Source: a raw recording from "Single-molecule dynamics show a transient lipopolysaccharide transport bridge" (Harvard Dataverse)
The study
The authors label one subunit of the machine (LptA, B, C, D or E), which carries LPS from the inner to the outer membrane, and film single molecules by TIRF microscopy in bacteria (inferred to be live Escherichia coli), tracking them or timing how long spots last.

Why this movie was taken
It is one of several recordings comparing cells with and without arabinose induction of an LptC-LptA fusion protein. This is an uninduced control, without arabinose. Grey spots are labelled LptB, the cytoplasmic ATPase of the inner-membrane complex (subunit inferred from strain numbers; tag and dye unknown). Only the cell side next to the coverslip is lit; cell outlines are not shown. There is one panel: a spot-rich 30.7 µm square crop, 0.080 µm per pixel after 2x enlargement. It has 150 frames, 0.50 s apart (0 to 74.8 s), the start of a 200 s recording. No stimulus is recorded. Images are lightly smoothed, with a static background subtracted and fixed contrast; the brightest objects saturate, and bleaching and drift are uncorrected. Spots may vanish by bleaching, blinking or leaving the lit zone; some may be dye on the glass. Brightness and spot counts are not comparable between movies.

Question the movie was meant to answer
Without induction of the fusion, how do LptB spots move, and how long does each stay visible?

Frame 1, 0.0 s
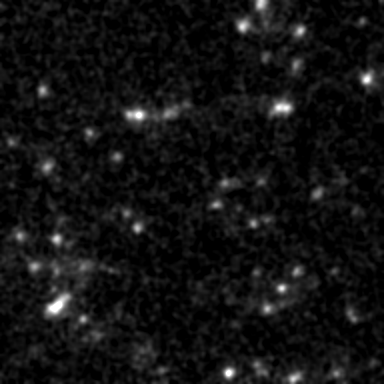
LptB is the ATPase that powers LPS export. In work on *E. coli*, two LptB subunits sit on the cytoplasmic face of the inner membrane beneath LptF and LptG. ATP binding and hydrolysis drive LPS out of the membrane and onto LptC, then along a periplasmic bridge containing LptA to LptD/E, which places it in the outer leaflet of the outer membrane. A complex joined to this bridge should be tethered at both membranes and barely move, whereas an unbridged one should diffuse within the inner membrane. LptB motion can therefore report indirectly on bridging, here without induction of the LptC-LptA fusion, although visible time also depends on bleaching and blinking.

At the start, labelled LptB is present as a few dozen separate spots, sparse enough to follow many individually. Several are compact, as expected for molecules that stayed nearly still during the exposure; fainter, smeared signals could be mobile LptB or molecules deeper in the lit zone. Some spots fall in short rows or groups a few micrometres across, probably marking individual cells. The brightest elongated or paired objects probably contain several labels, or are dye aggregates. One frame cannot establish mobility or bridging.

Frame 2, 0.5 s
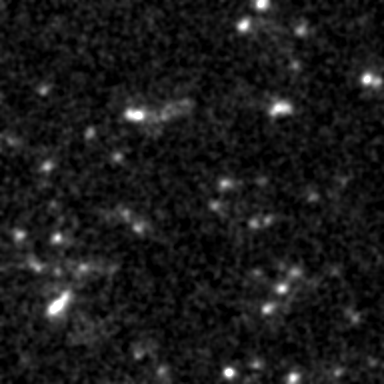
Over this first half second, LptB appears to behave in at least two ways. Many molecules hold position to within about 0.1 µm, including several in the cluster of compact spots at lower right. Small membrane proteins in live *E. coli* diffuse at roughly 0.05-0.4 µm²/s (PMC4276291), which would typically carry them 0.3-0.9 µm in this time. These LptB molecules are therefore probably slow or held. Bridging to the outer membrane could hold them, but so could dye stuck to the glass, and one step cannot separate these.

Other signal is less stable. Beside the bright pair at upper left, a compact patch gives way to a faint band about 3 µm long, plausibly mobile LptB smeared along one cell. One isolated spot right of centre dims and shifts about 0.4 µm, and a second spot appears roughly 0.9 µm from a bright stationary one. A few dim spots vanish. Diffusion, blinking, bleaching or axial movement could explain these changes, so they do not yet show bridge assembly or release.

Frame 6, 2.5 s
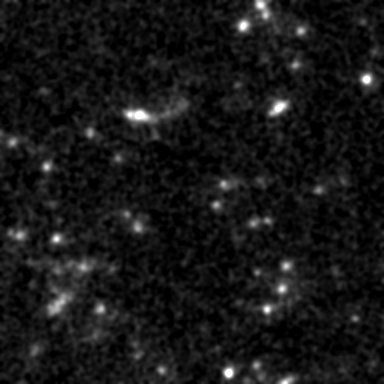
LptB now separates more clearly into held and mobile molecules. In the lower-right group, two spots stay in place for 2 s while a neighbour smears out, then reappears as a compact spot about 0.8 µm away. This local difference cannot be stage drift. If it is one molecule, it diffused in the inner membrane and then slowed, perhaps by joining a bridge, though one molecule could have replaced another. Near the top, a faint LptB signal likewise becomes a compact focus at 2.5 s, beside brighter held ones. The dim spot right of centre wanders and briefly smears. The long band at left keeps its outline while most of its foci change, as expected for LptB moving within a cell.

The brightest lower-left object splits into two foci about 1.3 µm apart, brightens at one end, then fades, mostly between 1.5 and 2.0 s. That argues against the fixed dye aggregate suggested earlier; several labelled LptB molecules rearranging and then bleaching or leaving the lit zone is more likely. Unchanging single spots could still be bridged complexes or dye on glass.

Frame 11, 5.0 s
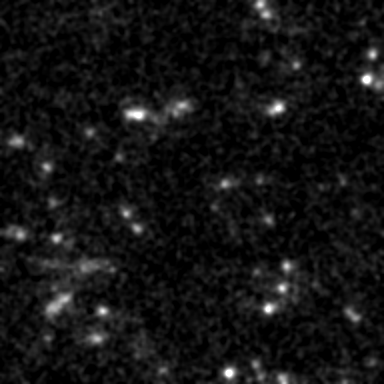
LptB keeps exchanging between smeared and compact states within individual cells, as expected if diffusing inner-membrane complexes sometimes pause. In the lower-left cluster, diffuse signal at 3.0 s becomes a compact spot at 3.5 s that then stays within about 0.3 µm to 5.0 s. One molecule slowing, perhaps on joining a bridge, would fit; so would a new one entering the lit zone. The three spots at lower right remain held for this whole interval, while the curved band at upper left keeps its path as its foci shift.

One bright, steady molecule near the top is present through 4.5 s and gone at 5.0 s, without moving first. That abrupt loss suggests bleaching or blinking, so its visible time need not measure bridge lifetime.

The lower-left pair briefly rebrightens at both foci at 3.5 s, so its earlier fading was not entirely bleaching, as I suggested; blinking, axial movement or molecular exchange must contribute.

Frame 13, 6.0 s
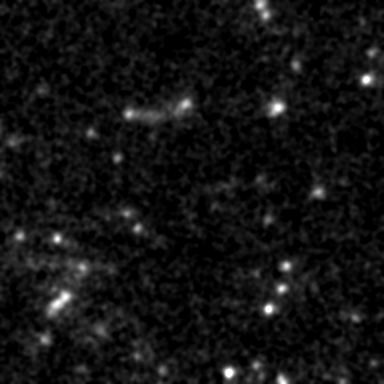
Mobile LptB keeps redistributing inside fixed cell outlines while a held population stays put, which supports diffusion along the inner membrane with some complexes restrained. The bright end of the curved upper-left band holds two adjacent foci. A smear extends inward from them at 5.5 s, and by 6.0 s the inner one is gone while the outer one has not moved. It now shares the band with a focus at the opposite end, about 4.6 µm away, and a smear between. Escape of the inner molecule would fit, but signal in that half falls by about a quarter, so bleaching fits too. Several molecules are probably involved, so the smear's length cannot give one molecule's speed. The long left band similarly dims, leaving one compact focus.

The lower-right trio remains held, now for this whole second as well. In the lower-left cluster, a compact molecule dims in place at 5.5 s and is absent at 6.0 s. Release into fast diffusion, bleaching or axial movement could all explain this. Another LptB spot becomes compact right of centre at 5.5 s and holds within about 0.2 µm to 6.0 s, too briefly to call it bridged.

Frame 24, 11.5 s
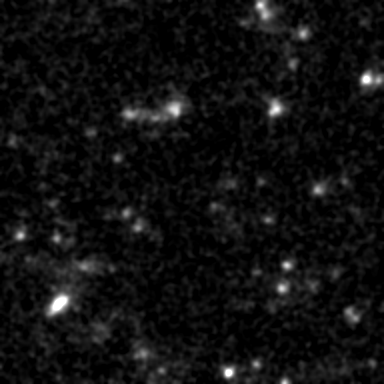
A subset of LptB stays held for seconds, without the fusion having been induced. Two of the lower-right trio keep their places for this whole 5.5 s, as native bridging would predict, though dye on glass would too. The third holds to 8.5 s, then shifts 0.3-0.4 µm at 9.0-10.0 s while still bright, smears at 11.0 s and leaves only faint signal at 11.5 s. Loosening before loss favours release into the membrane over bleaching in place, and makes fixed dye unlikely at that site.

In the long left band, LptB gathers at one end by 6.5 s, stays compact to 9.0 s, then disperses, as expected for a transient pause, though the molecules could have exchanged. A molecule appears near the top by 7.0 s and holds to 11.5 s, about 0.3 µm from where a dimming one was last seen. It could be a new arrival or the same molecule after a dark period. The bright upper-right focus creeps about 0.6 µm as it fades to 8.5 s, then recovers in its new place by 10.0 s, so dimming need not end a binding event. The lower-left foci merge into one saturated body, hiding any exchange within it.

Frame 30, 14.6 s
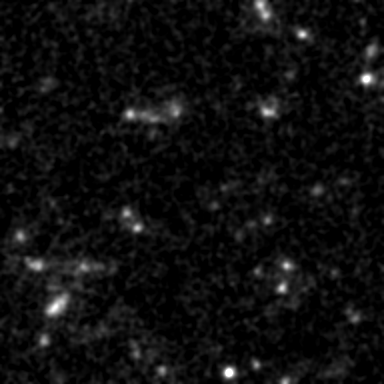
Two LptB populations persist: one stays held for many seconds without fusion induction, while the other alternates between pausing and diffusing along the membrane. Both lower-right survivors still hold their places, one since the start (14.6 s) and the other since it settled at 2.0 s. The near-top molecule has held since 7.0 s. Native bridging or dye on glass could still explain most of these, though the one that settled after moving is unlikely to be fixed dye.

Right of centre, a compact LptB focus loosens into a streak about 2 µm long by 12.0 s, then a dimmer focus re-forms at almost the same site. That is the clearest pause, escape and re-pause so far, though a different molecule could have arrived. In the long left band, LptB gathers at the far end by 14.6 s, about 3.6 µm from a focus that is still present, so at least two molecules contribute.

The merged lower-left body resolves again into two foci about 1.1 µm apart, then blurs, indicating local redistribution of several labels. Two dim molecules above and left of centre, and a brighter one just above the long band, vanish in place by 12.6 s; bleaching or blinking is as likely as release.

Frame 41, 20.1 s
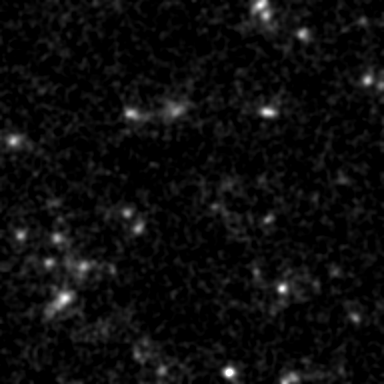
LptB continues to pause and escape in some places while other molecules stay held. In the long left band, the compact focus at the far end disperses between 14.6 and 15.6 s. That end then stays diffuse until a compact focus forms at 20.1 s, about 0.8 µm inward, while a dimmer focus farther along the band holds throughout. That fits complexes diffusing along the inner membrane and slowing again, perhaps on a bridge, though the molecule may be a different one.

Just above the band, LptB reappears by 16.1 s within about 0.1 µm of the site vacated at 12.6 s, and holds to 20.1 s. The same molecule recovering from a blink is the simplest reading; recapture at one site would also fit. The compact focus below the lower-left body smears by 15.6 s and is then lost, more like escape than simple bleaching.

One of the two lower-right molecules dims and disappears in place between 19.1 and 20.1 s, so bleaching, blinking and release all remain possible. Its neighbour and the near-top molecule stay held, the latter now for about 13 s. The lower-left body resolves into two foci, then its lower end fades.

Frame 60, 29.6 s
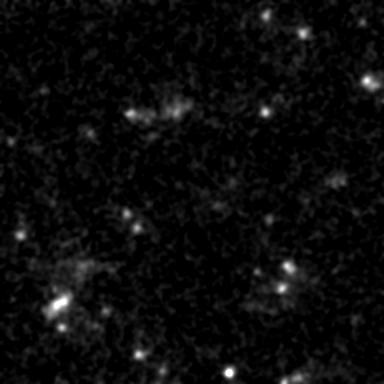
LptB keeps switching between mobile and held states, and its pauses last very different times. The long left band's new focus lasts to 21.6 s and is gone at 22.1 s, too brief a pause to support the bridging I suggested. In the upper-left curved band, signal gathers at one end by 23.1 s and spreads again by 25.1 s, while a focus about 3.5 µm away stays put throughout. Restraint therefore probably acts on individual complexes rather than on the whole membrane.

At lower right, haze beside the surviving held molecule condenses at 27.1 s into a focus that settles within about 0.1 µm of the site vacated near 20 s and stays there to 29.6 s. Another sits about 0.7 µm beside it at 27.6-28.1 s. Recapture from the mobile pool at a preferred site would fit, although the first molecule may simply have been dark. Mobile neighbours make a real cell likely there, weakening the dye-on-glass explanation.

Below the lower-left body, one focus appears by 23.1 s and another, nearer the bottom, becomes compact at 27.6 s; both hold to 29.6 s, consistent with capture or dye recovery. One nearby focus fades in place. The near-top molecule has now held for about 22 s without fusion induction.

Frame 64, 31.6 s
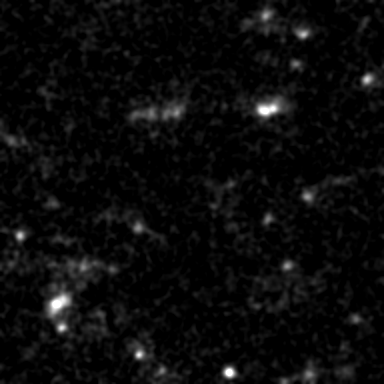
LptB moves both into and out of restrained states in these 2 s, as expected if inner-membrane complexes diffuse between temporary holding sites. Above and right of centre, diffuse LptB appears beside a held focus at 30.1 s and condenses into a second focus about 1.3 µm away by 30.6 s. The separation then shrinks to about 0.8 µm by 31.6 s as both foci brighten and a halo remains. Several mobile labels probably gathered there, though movement deeper into the lit zone could add brightness; separate foci do not show that complexes bound each other.

Elsewhere, restraint ends. In the curved upper-left band, the end focus loosens into diffuse signal by 30.1 s. One of the lower-right pair smears at 31.1 s and is gone by 31.6 s, leaving faint signal around its site, which favours escape over simple bleaching. Its partner dims but stays in place. The near-top molecule has now held for about 24 s, so long-lived and brief restraint coexist without fusion induction.

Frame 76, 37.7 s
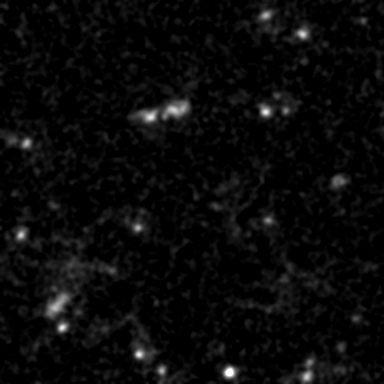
Restrained LptB shows contrasting fates here: some molecules break away and diffuse, while others stay held. At lower right, the focus that had returned to its site holds to 36.6 s, shifts about 0.7 µm at 37.1 s and leaves only haze at 37.7 s, as expected for escape. Right of centre, a compact focus keeps its place to 33.1 s, when a second appears about 2 µm away along the path of an earlier faint streak; only the second remains at 33.6 s. It dims and reappears as a broad patch about 2.8 µm from the first site by 37.7 s. Rapid escape would fit, but seeing both at 33.1 s could equally mean two molecules.

The bright gathering above persists only briefly. It merges by 32.6 s, then dims to one focus that never leaves its site, with two weaker neighbours by 35.6 s. Dispersal, bleaching or both would fit.

In the long left band, LptB pauses at 34.6-36.6 s, then disperses, and a dim focus held there since the start is gone by 37.1 s; in the curved band LptB gathers into foci. The lower-left body loses much signal between 32.6 and 33.6 s without changing site, favouring bleaching or axial movement. The near-top molecule has now held for about 30 s, so long restraint still occurs without fusion induction.

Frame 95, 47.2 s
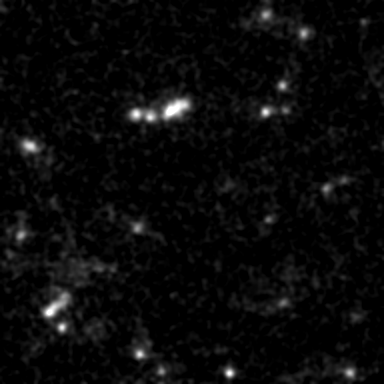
LptB keeps pausing and escaping, and some pauses now recur at one place. In the long left band, a compact focus forms near the left end at 39.2 s, disperses, and returns within about 0.1 µm at 42.2 s, the same place as the pause at 34.6-36.6 s. It weakens, then appears with a second focus 1.3 µm away at 45.7 s before both dissolve. This could mark a preferred capture site, perhaps a bridge component in the outer membrane, but a nearby cell end or shallow membrane would also favour repeated detection.

In the curved band, one focus that formed at about 37.7 s keeps its site to 47.2 s. Beside it, a smear present at 42.7 s tightens by 44.2 s into another focus about 1.2 µm away that also holds, as expected if mobile complexes become restrained one at a time. Near the lower-right edge, the old foci vanish as another appears about 3 µm away within 1.5 s, too far for typical membrane diffusion, so it is probably a different molecule.

The lower-left body rebrightens, so bleaching alone cannot explain its earlier loss. The near-top molecule has now held for about 40 s.

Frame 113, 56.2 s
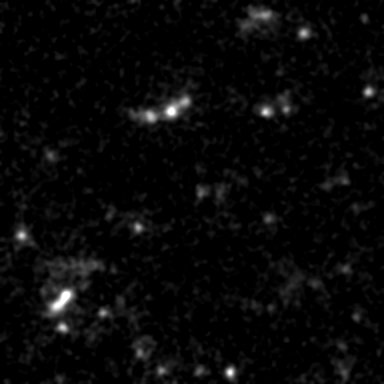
LptB restraint continues to end one complex at a time, even inside a single cell. In the curved band, one of the two foci about 1.2 µm apart loosens into a smear by 48.7 s, while its partner holds to 56.2 s. At the other end, merged signal resolves by 53.2 s into two foci about 1.5 µm apart. Local attachment, perhaps to a bridge, would explain this better than a generally stiff membrane.

Near the bottom, a focus in place since 27.6 s drops to about half its brightness between 53.7 and 54.7 s but stays in place amid haze. Each complex contains two LptB subunits, so loss of one of two labels would fit without any release. Near the top, mobile LptB appears about 1.2 µm from a focus held since 2.5 s and smears into a patch about 3 µm wide by 56.2 s. The held focus dims within the patch but does not leave its site, so held and mobile LptB lie side by side. The other near-top molecule reaches about 49 s.

LptB in the long left band stays mostly diffuse, lending no new support to a preferred capture site. The lower-left body fades, then rebrightens sharply at 56.2 s, again indicating blinking, axial movement or exchange.

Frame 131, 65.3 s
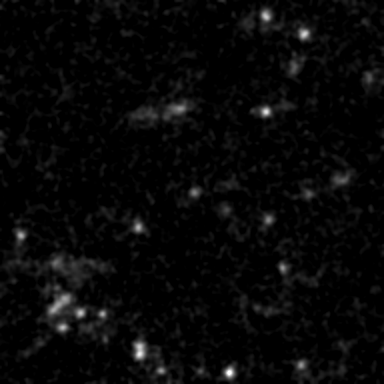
LptB moves in both directions between mobile and restrained states here. Near the centre, diffuse signal at 56.2 s condenses by 57.2 s into a focus that keeps its site to 61.2 s, beside a mobile streak, then loosens at 61.7 s. That is a clear pause and escape, as expected if a diffusing complex was briefly tethered. Near the top, haze clears from around the focus held since 2.5 s, and its long-held neighbour has now lasted about 58 s.

Near the bottom, the dimmed focus never leaves its site and roughly doubles in brightness by 63.8 s. A label recovering from a blink would explain that as well as a new arrival. By 65.3 s a second focus lies about 0.5 µm away.

Most of the curved band's foci loosen into dimmer smears by 57.7 s, and the last by 62.8 s, so escape and bleaching may both act. In the long left band, a focus present by 59.2 s is joined by another about 1 µm nearer the left end at 60.2 and 61.7 s; the end one then brightens to 63.3 s and disperses. It lies within about 0.2 µm of the site used at 42.2 and 45.7 s, reviving the idea of a preferred site or cell end.

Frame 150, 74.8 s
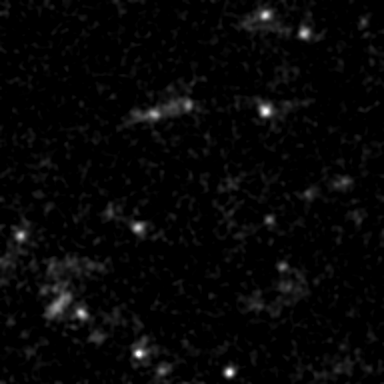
LptB ends this segment as it began, with held molecules beside others that roam confined paths. The lower-left body now looks like mobile LptB confined to a short cell or cell region. Labels fill a fixed outline about 2 µm long to 70.3 s, concentrate at one end at 71.8 s and at the other, about 1.6 µm away, at 73.3 s, then dim. Redistribution would explain this, though different labels could brighten in turn. In the curved band, foci form near both ends at 71.8 s, blur, then reappear about 2.8 µm apart. In the long left band, brief foci return to the same place near its left end at 65.8-66.8 and 69.8-72.3 s, strengthening the case for a preferred site or a cell end.

Three losses near the lower-left body and the bottom occur without visible movement: one focus of the bottom pair by 66.8 s, and two beside the body by 69.8 and 71.8 s, the first after about 46 s in place. Bleaching or release could explain each. The two near-top molecules have now held for about 72 and 68 s. Native LptC and LptA could bridge these without the fusion, but bridging remains unproven.

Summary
LptB is the ATPase of the inner-membrane LptB₂FG complex. Other work shows that it powers LPS extraction and transfer onto LptC, then along an LptA bridge to LptD/E. A bridged complex should barely move, whereas an unbridged one should diffuse. Without fusion induction, labelled LptB showed both behaviours throughout.

Some molecules stayed put: two near the top held from 2.5 and 7.0 s to 74.8 s. Others shared elongated paths, probably single cells, and alternated between smears and foci. In the curved upper-left band, one focus of an end pair was lost by 6.0 s, new foci settled from about 37.7 and 44.2 s, and one loosened by 48.7 s. The long left band held brief foci at 6.5-9.0, 20.1-21.6 and 34.6-36.6 s. Lower-right foci loosened and escaped at 9.0-11.5, 31.1-31.6 and 37.1 s. Several losses occurred without movement, so bleaching or blinking contributed. Held and diffuse LptB still coexisted at 74.8 s.

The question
The movie answers partly. LptB moves in at least two ways: held, with a scatter of about 0.05 µm at the steadiest sites, or diffusing along paths up to about 4.5 µm long, with apparent switching (2.0-2.5, 9.0-12.0, 27.1, 30.1-31.6, 37.1 and 56.2-61.7 s). Visible times range from about a second to the whole 74.8 s: five sites, two left of centre, one right of it and two at the bottom, stay occupied throughout, although this does not prove one molecule at each. The times are not bridge lifetimes: bleaching, blinking, exchange and dye on glass remain possible, and the longest are cut off by the segment's end. Little movement is not proof of bridging either: TonB in the inner membrane and FepA in the outer membrane are confined to patches of about 0.27 and 0.18 µm radius (PMC5147803). In one induced field, 42% of foci lasting 2 s also lasted 10 s, against 19% here and 17% in another uninduced field. With far fewer spots in that field, this is only a hint.

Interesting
1. *Some sites are reused.* In the long left band, brief foci return to within about 0.3 µm of one place near its left end from 34.6 to 72.3 s. At lower right, a site vacated near 20 s is refilled at 27.1 s within about 0.1 µm. A stable outer-membrane LptD/E partner could recapture LptB, but a cell end, or one held molecule blinking, would look similar. Confidence: moderate for recurrence, low for recapture. Two-colour LptD-LptB imaging would test it.

2. *Bleaching may set the clock.* Mean frame brightness falls by about two-thirds over 74.8 s, and only a minority of the foci held at the start survive, as bleaching alone could produce, although fading background could contribute. Haze remains in both bands and at lower right, perhaps replenished from the unlit side. Confidence: moderate. Varying laser dose and frame interval would test it.

3. *Restraint durations differ.* Pauses of seconds and holds over a minute could reflect weak encounters and full bridges. Confidence: low, because glass-bound dye could supply long holds. Depleting LptA or LptC, with dye-only and unlabelled-strain controls, should selectively remove bridge-dependent holds.

